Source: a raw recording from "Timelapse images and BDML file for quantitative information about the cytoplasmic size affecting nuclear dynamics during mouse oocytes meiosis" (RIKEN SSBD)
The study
The authors follow live mouse oocytes with normal, experimentally halved or doubled cytoplasm through meiosis I by 3D confocal time-lapse, to test how cytoplasm size affects the acentrosomal spindle and the chromosomes.

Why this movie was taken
It is one of several kinetochore recordings, made to compare oocytes of different cytoplasm size; this one is a control with normal cytoplasm volume. Magenta: chromosomes (H2B-mCherry). Green: kinetochores (2mNeonGreen-CENP-C). The spindle is unlabelled and may be seen side-on, tilted or end-on. One panel, about 27 µm wide (0.104 µm per pixel), covers the chromosome region, not the whole cell. There are 121 frames, listed as 3 min apart (0 to 360 min from the first frame); the time of nuclear envelope breakdown is not recorded, and the movie may cover only part of meiosis I. Each frame is a maximum projection of 17 planes 1.5 µm apart, so depth is lost; it is lightly smoothed, with fixed contrast. Segments were joined and reversed so that time runs forward (order inferred from meiotic stages). Any black edge strips appear to be drift-correction padding.

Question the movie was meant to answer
How do the chromosomes and their kinetochores move and become arranged over time in an oocyte with normal cytoplasm volume?

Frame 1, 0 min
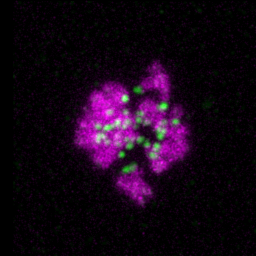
A mouse oocyte enters meiosis I with 20 bivalents, each made of two homologues held together by crossovers and arm cohesion. The two sister kinetochores of a homologue normally act as one unit, so a bivalent has two attachment sites that must end up facing opposite poles. With no centrosomes, many small microtubule-organising centres and chromosome-driven nucleation build a microtubule ball that slowly becomes bipolar. In other work on mouse oocytes, bivalents first spread over the surface of this ball, gather in a belt around its equator, and biorient only after repeated attachment corrections. This control oocyte shows how that proceeds with normal cytoplasm volume, for comparison with halved or doubled cells.

The chromosomes are condensed but not yet aligned, which fits early prometaphase. H2B marks an irregular cluster roughly 12 µm wide, with two bivalents or small groups standing apart on opposite sides. CENP-C foci lie mostly toward the interior, around a chromatin-poor gap, while the arms point outward; the outlying chromosomes show this most clearly. Mouse centromeres sit at chromosome ends, so this polarity suggests that kinetochores are drawn toward a central microtubule mass while the arms are pushed out. That mass is unlabelled, so this is inference. I see no plate and no consistent pole-to-pole separation of kinetochore pairs, although projection merges foci at different depths.

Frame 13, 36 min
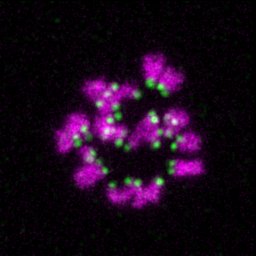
The bivalents are spreading apart around a growing central space, the step expected as the microtubule ball enlarges and carries them on its surface. For about 12 min they mostly shuffle within the cluster. From about 18 to 30 min the cluster breaks up into separate bivalents and small groups, and by 36 min the set spans roughly 16 µm, up from 12 µm in its narrower direction.

Most outer bivalents point their CENP-C ends inward and their arms outward, strengthening the earlier inference of a central microtubule mass. Chromokinesins such as Kid probably push the arms out while kinetochores hold microtubules, largely from the side. One rod-shaped bivalent shows two foci close together at its inner end, so its kinetochores are not visibly pulled apart in this view; separation in depth would be hidden.

The outline resembles a ring, but chromosomes still overlie its middle. They could lie on the near or far side of a shell, so a belt seen end-on is not established.

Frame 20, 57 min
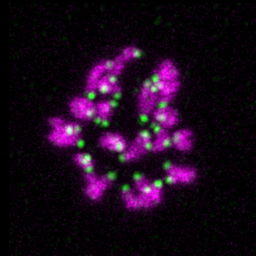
The bivalents have stopped spreading and are now rearranging locally: the set still spans about 16–17 µm, so the microtubule mass has probably stopped enlarging for now while attachments change. Between 42 and 48 min the top of the ring-like outline opens, as bivalents on one side form a column running inward and those on the other form an arc.

Some kinetochore pairs now look pulled apart. The rod-shaped bivalent on the rim, noted earlier for its paired inner foci, keeps them 0.7–0.9 µm apart until 51 min, and only then do they separate to about 1.5 µm, although tilting could contribute. An interior rod keeps a CENP-C focus near each end throughout, and from 48 min a column chromosome looks similar, unless neighbours overlap. These may be homologous kinetochores under opposing pull, an early step toward biorientation.

Many outer bivalents, especially at the bottom, still point their kinetochores inward. The candidate stretched bivalents do not share a clear axis, and there is no plate, so this remains prometaphase.

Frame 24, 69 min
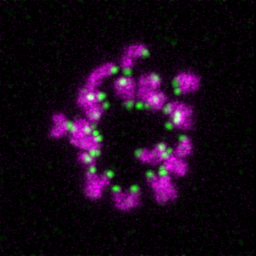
The bivalents are clearing from the middle and gathering into a ring, probably the prometaphase belt around the microtubule mass seen close to its axis. One interior bivalent travels about 3 µm to the rim, mostly between 60 and 66 min, while the inward-running column shortens and its members join the wall. The set still spans about 16–18 µm, so this is redistribution rather than further spreading. A cleared centre makes a belt likelier than a filled shell, although depth remains hidden.

CENP-C foci line much of the cavity, with arms outside, as expected if kinetochores contact the mass while chromokinesins push the arms out. Several lower bivalents show two foci about 2 µm apart along the inner face, consistent with side-on attachment.

If this view is end-on, the separations I earlier read as possible early biorientation lie mostly across the spindle axis, weakening that reading. Two upper rods have foci at opposite ends, and the interior rod still projects inward, so the arrangement is incomplete.

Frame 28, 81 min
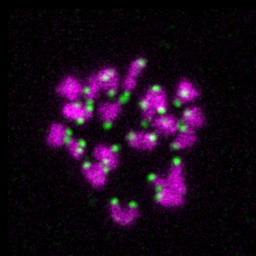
The ring of bivalents is lost from view as chromosomes come to overlie its middle, so the belt-like arrangement has either loosened or turned away from an end-on view. The cavity stays largely open until 75 min. By 78 min bivalents from both sides overlap it, and by 81 min only irregular gaps remain. The set still spans about 17–18 µm both ways. A flat, one-layer belt that simply tilted should have narrowed in one direction, but a belt that is broad along its axis would not. Nor does a shell covered on all sides fit easily, because bivalents on its near and far faces would have hidden the clear centre seen a few minutes earlier. A broad belt that is turning, or bivalents leaving the rim, remain possible, and lost depth prevents a choice.

Some bivalents appear to be under opposing pull. The interior rod separates from the wall by about 78 min, keeping a CENP-C focus at each end about 2 µm apart. An upper rod straightens, with end foci going from about 2.7 to perhaps 4 µm apart, although crowding makes its lower focus uncertain. The lowest bivalent forms a U, its foci toward the centre and its arms looping outward. These axes differ, so kinetochores are probably still exchanging attachments in prometaphase.

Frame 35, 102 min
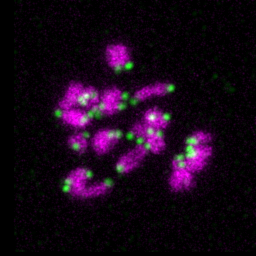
The whole bivalent set is turning while single bivalents come under stronger opposing pull. Rim bivalents all around the set move the same way, clockwise in this view, and the upper rod turns about 45°, mostly after 90 min. Such shared motion suggests that the microtubule mass, or the whole oocyte, is rotating, which supports the rotation I suspected at 81 min.

The upper rod keeps its end foci about 4 µm apart as a neighbour's focus moves off, settling the earlier doubt. The interior rod swings much further than the set, well over 90°, and its end foci separate from about 2.2 to 3.7 µm, mostly after 90 min. It has probably exchanged or strengthened attachments, although tilting could add apparent length. The two rods, once about 65° apart, now lie within about 20°, a first hint of a shared pole-to-pole axis.

Others lag: the detached top bivalent and the group on the opposite flank still point paired CENP-C foci inward. There is no plate, so bipolarity remains unproven.

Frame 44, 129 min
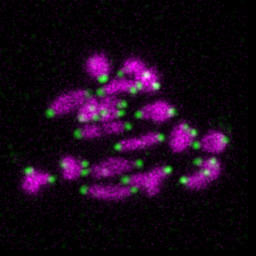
The microtubule mass now behaves as a bipolar spindle, its axis running roughly across this view, and it pulls homologous kinetochores in opposite directions. The bivalent set lengthens along this axis from about 16.5 to 21 µm within 6 min, reaches about 24 µm at 114–123 min as outlying bivalents stand toward both presumed poles, and shortens again to 21–22 µm by 129 min. Part of the sudden lengthening could come from an already elongated spindle turning into the image plane.

The U-shaped bivalent opens into a straight rod by 108 min, its end foci over 5 µm apart, and the interior rod swings toward the same axis. By 129 min at least six bivalents are rods with CENP-C at each end, separated by 3.5–5.5 µm and lying within about 30° of one another. Opposing pull resisted by crossovers and arm cohesion would produce this stretching, so most are probably bioriented, and bipolarity is now well supported.

Congression lags: the rods are staggered along the axis, without a plate. Bent or compact bivalents remain toward both presumed poles, and the top bivalent still points its unresolved CENP-C signal inward.

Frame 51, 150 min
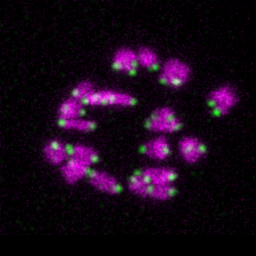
The bipolar spindle has probably tilted out of the image plane, so the bivalents look less stretched. Between 129 and 135 min the set shortens along the presumed axis from about 22 to 17 µm but stays about 16 µm across it. Three traceable rods drop together from roughly 5 to 3.3–3.5 µm between end foci, yet stay straight, two keeping their direction. Weaker opposing pull or real spindle shortening could contribute.

A cavity opens by 144 min, with bivalents along both flanks. An oblique belt around the microtubule mass could look like this, but the earlier ring was soon lost from view and depth is hidden.

One bivalent, probably the one with foci 3.5 µm apart at 129 min, moves outward about 7 µm as others on its side move inward, and now faces inward with foci about 1.1 µm apart. Tilt, or lost biorientation, could explain it. The top group also faces inward; there is still no plate.

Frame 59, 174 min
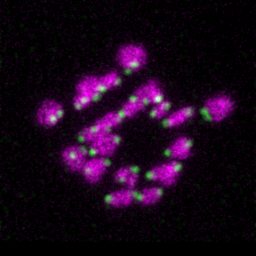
The bivalents are sorting into a tilted belt around a bipolar spindle, strengthening the oblique-belt reading over a scattered shell. By 162–165 min about 19 of the expected 20 bivalents can be told apart. Roughly eleven form an inner ring around a clear centre. Wherever they sit on it, most carry end foci about 2 µm apart along roughly the same direction, rather than radially, as biorientation on one shared axis predicts.

Between 165 and 171 min this axis turns about 20–25° counterclockwise and several rods lengthen to about 3 µm. So many bivalents changing at once suggests the spindle swung partly back toward the image plane, although stronger pull could add to the stretch.

Rounder bivalents outside the ring lag, their paired kinetochores facing inward. The outlier noted at 150 min returns inward by 159 min, its foci now about 2 µm apart; another probably moves out by 171 min. At 174 min three remain outside at the top and flanks, so congression is incomplete.

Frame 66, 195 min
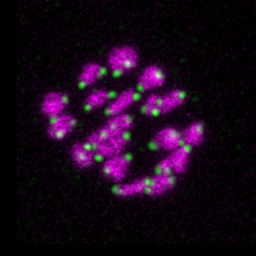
The bioriented belt is taking in its last stragglers, so congression is nearing completion. The outlier on the right flank stays put until about 183 min, its paired CENP-C foci facing inward. In the next 12 min it travels about 6 µm, past the rim and over the former cavity, a mean of about 0.5 µm per minute. From about 189 min its foci seem to move to opposite sides, about 2.4 µm apart by 192 min, though a neighbour's focus could be mistaken for its second one. Probably it slid along microtubules and then gained an attachment to the far pole. The left outlier closes up with its neighbours, and the top bivalent's foci part from about 0.9 to 1.6 µm.

The set shrinks from about 21 to 17 µm across the flanks, while clear rods lie within about 10° of one another, their foci mostly 2.5–3.5 µm apart. This shared pull fits one bipolar spindle still tilted out of the image plane, so a compact plate, if forming, would look broad here. Bivalents filling the centre suggest a move from hollow belt toward filled plate, but depth could also produce this overlap.

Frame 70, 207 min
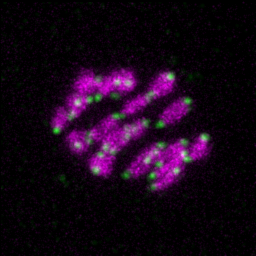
The bipolar spindle now holds almost all the bivalents parallel to one axis, and the last outer ones are joining their neighbours. The straggler that had crossed the cavity stands clear at 198 min with a CENP-C focus at each end, about 2.9 µm apart, which largely settles my doubt about its second focus and makes biorientation likely. By 201 min it has apparently merged into the lower flank. The left bivalents and the top bivalent close up with the rods between them, forming a continuous row by 207 min; the top bivalent's foci still lack clear opposing separation.

The shared axis turns about 10° counterclockwise, mostly between 198 and 204 min. Over the same minutes one upper rod lengthens from about 2.2 to 3.2 µm, easing back to 2.7 µm by 207 min, and a right-hand rod goes from 3.2 to 3.7 µm, through slightly stronger pull or less tilt.

There is still no compact plate: about four bivalents lie end to end along the axis, spanning roughly 13 µm. They may be the near and far sides of a tilted belt, or still be congressing, so completion remains unproven.

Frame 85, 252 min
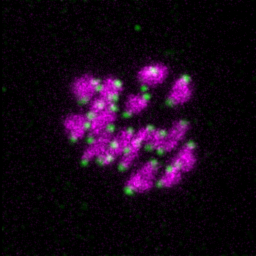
The bivalents now form a metaphase-like belt on the bipolar spindle, briefly seen almost side-on as the spindle swings. Between 207 and 228 min their spread along the shared axis falls from roughly 13 to 10 µm; the axis turns about 30° counterclockwise by 216 min, then swings most of the way back. By 228 min the bivalents make a slightly bent band about 16 µm long, with many CENP-C foci along its two edges, as expected when homologues are pulled toward opposite poles. Congression may have contributed, but the band is still about two bivalents deep.

From 228 to 252 min it opens again to about 14 µm along the axis and 15 µm across it, while most traceable rods stay parallel with end foci 2.8–3.9 µm apart. Renewed tilt probably exposes the belt's face, although real loosening could add to the spread. This supports reading the bivalents lying end to end at 207 min as near and far sides of a tilted belt.

The uppermost bivalent, perhaps not the earlier laggard, has foci about 2.1 µm apart. No homologues have visibly separated, so anaphase has not begun.

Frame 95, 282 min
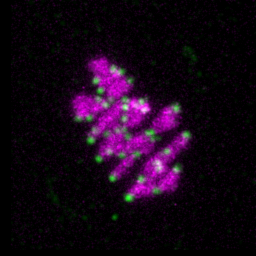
The bioriented belt tightens again along the spindle axis, and homologues remain joined, so the oocyte is still in a metaphase-like state. The set shortens along the rods' shared direction from about 14 to 10 µm, with a marked step after 276 min, but stays about 15–16 µm across it. The clearly separate right-hand bivalent lengthens from about 3.1 to 3.8 µm between its CENP-C foci and turns about 13° clockwise. A narrower belt with longer rods is what a spindle swinging back toward the image plane predicts, though congression and stronger pull could contribute.

The uppermost bivalent, its foci about 2.1 µm apart at 252 min, stands apart until 276 min, then apparently closes in among its neighbours; crowding hides its kinetochores. Nearby foci sit side by side at some rod ends, most clearly at 276 min. They could be resolved sister kinetochores or overlapping bivalents. The band is still more than one bivalent deep, so a single flat plate is not established.

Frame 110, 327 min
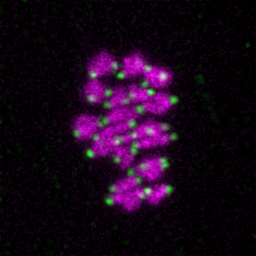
The bipolar spindle swings clockwise about 25–30° within this view, mostly after 297 min, carrying the bioriented belt with it. The clear right-hand bivalent turns with the set while its CENP-C foci stay about 3.5–4 µm apart, so this looks like rotation largely in the image plane rather than another change in tilt or pull.

The belt stays about 16–17 µm long and 9.5–11.5 µm deep, still at least two staggered bivalents along the axis: its near and far sides, or incomplete alignment. Three upper bivalents separate from the earlier crowd by 327 min, each with opposed foci 2–3 µm apart along nearly the shared axis. Biorientation there is now likely; several outer arms bulge away from the belt, as expected on a spindle's surface.

At 318 min one apparent rod shows two foci about 0.5 µm apart at each end. The pair at its outer end lay about 0.9 µm apart 3 min earlier and is over 1 µm apart 3 min later, and the whole set never shows more than about 40 foci, the number expected if each homologue has one. Overlapping neighbours therefore explain the doublets better than resolved sisters, in line with other mouse oocytes, where sister kinetochores in meiosis I look like a single unit (PMC4823989). No homologues separate; anaphase has not begun.

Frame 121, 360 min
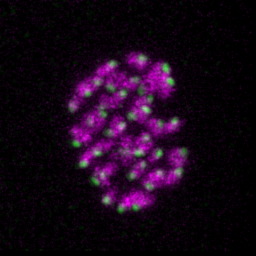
The oocyte has probably just begun anaphase I, with homologues coming apart between 357 and 360 min. Until 357 min the bioriented belt keeps its two-tier arrangement: its rods swing unevenly back counterclockwise, and the round left-flank bivalent keeps opposed CENP-C foci. By 360 min such large, broad bivalents have largely given way to many narrower chromatin bodies with dark gaps between them. On both outer flanks, several bodies carry a focus outward with arms trailing inward, as expected of homologues pulled poleward. Separase cleaving arm cohesin, after the checkpoint is satisfied, would release the crossovers this abruptly, but neither is visible.

The set widens modestly along the shared axis, from about 12 µm at 354 min to nearly 14 µm, and two separate groups are not yet resolved. Foreshortening by renewed tilt could explain foci only about 1.5 µm apart, but less readily the apparent splitting of the chromatin. The movie stops here, so full segregation is unseen. Biorientation therefore seems to have been sufficient without a flat, single-layer plate ever being clear in this view.

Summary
Twenty bivalents must place their homologous kinetochores under pull from opposite poles of a spindle built without centrosomes. At 0 min they form a prometaphase cluster, mostly with CENP-C ends inward and arms outward, probably around an unlabelled microtubule ball. They spread from about 12 to 16 µm by 36 min, as this ball presumably grows, and form a ring with a clear centre at 69–75 min that is lost from view by 81 min. The set rotates until 102 min, then lengthens along one axis to about 24 µm by 114–123 min. By 129 min at least six bivalents are parallel rods stretched 3.5–5.5 µm, showing that a bipolar spindle is probably pulling. Apparent tilting shortens them by 135 min; a belt then forms (174 min) and late bivalents join it through about 207 min. A metaphase-like belt, broadened or narrowed as the spindle swings, persists from 228 to 357 min. At 360 min the chromatin divides into narrower bodies, many with outward kinetochores, so anaphase I has probably begun.

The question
Kinetochores first face inward, then separate bivalent by bivalent along differing axes (57–102 min), and later align along one shared axis (129 min onward). Congression follows biorientation in many bivalents, while stragglers face inward until late; one crosses the set and shows opposed foci at 198 min. The final arrangement is a belt about two bivalents deep, clearest at 228, 282 and 327 min. The movie answers this partly: the sequence and local stretching are clear, but projection hides depth and the unlabelled spindle leaves tilt and true alignment uncertain. Anaphase is only just visible at 360 min, and size effects need the halved and doubled oocytes.

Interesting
1. The prometaphase ring is lost from view within about 6 min (75–81 min) and the set then rotates. An early belt may be unstable before firm bipolarity, or a broad belt may simply be turning away from an end-on view. I am sure that the clear centre fills, unsure of the cause. Tracking kinetochores in 3D with labelled microtubules and organising centres would separate these.

2. Late bivalents keep paired kinetochores facing inward, and one apparently biorients after travelling about 6 µm (183–195 min). Lateral sliding before correction could explain this; I am fairly sure of the movement, less of the mechanism. Inhibiting CENP-E or Aurora B/C, with 3D tracking, would test it.

3. Homologues probably begin separating at 360 min without a clear flat plate, so biorientation may suffice without one. A halved-cytoplasm recording from the same dataset ends with a similarly abrupt narrowing of the chromatin bodies, which supports anaphase onset. My confidence is moderate. Mad2 and securin reporters with 3D plate measurements would test it. Foci briefly doubled at rod ends (318 min) are better explained by overlapping bivalents than by resolved sisters, since only about 40 foci are ever seen.

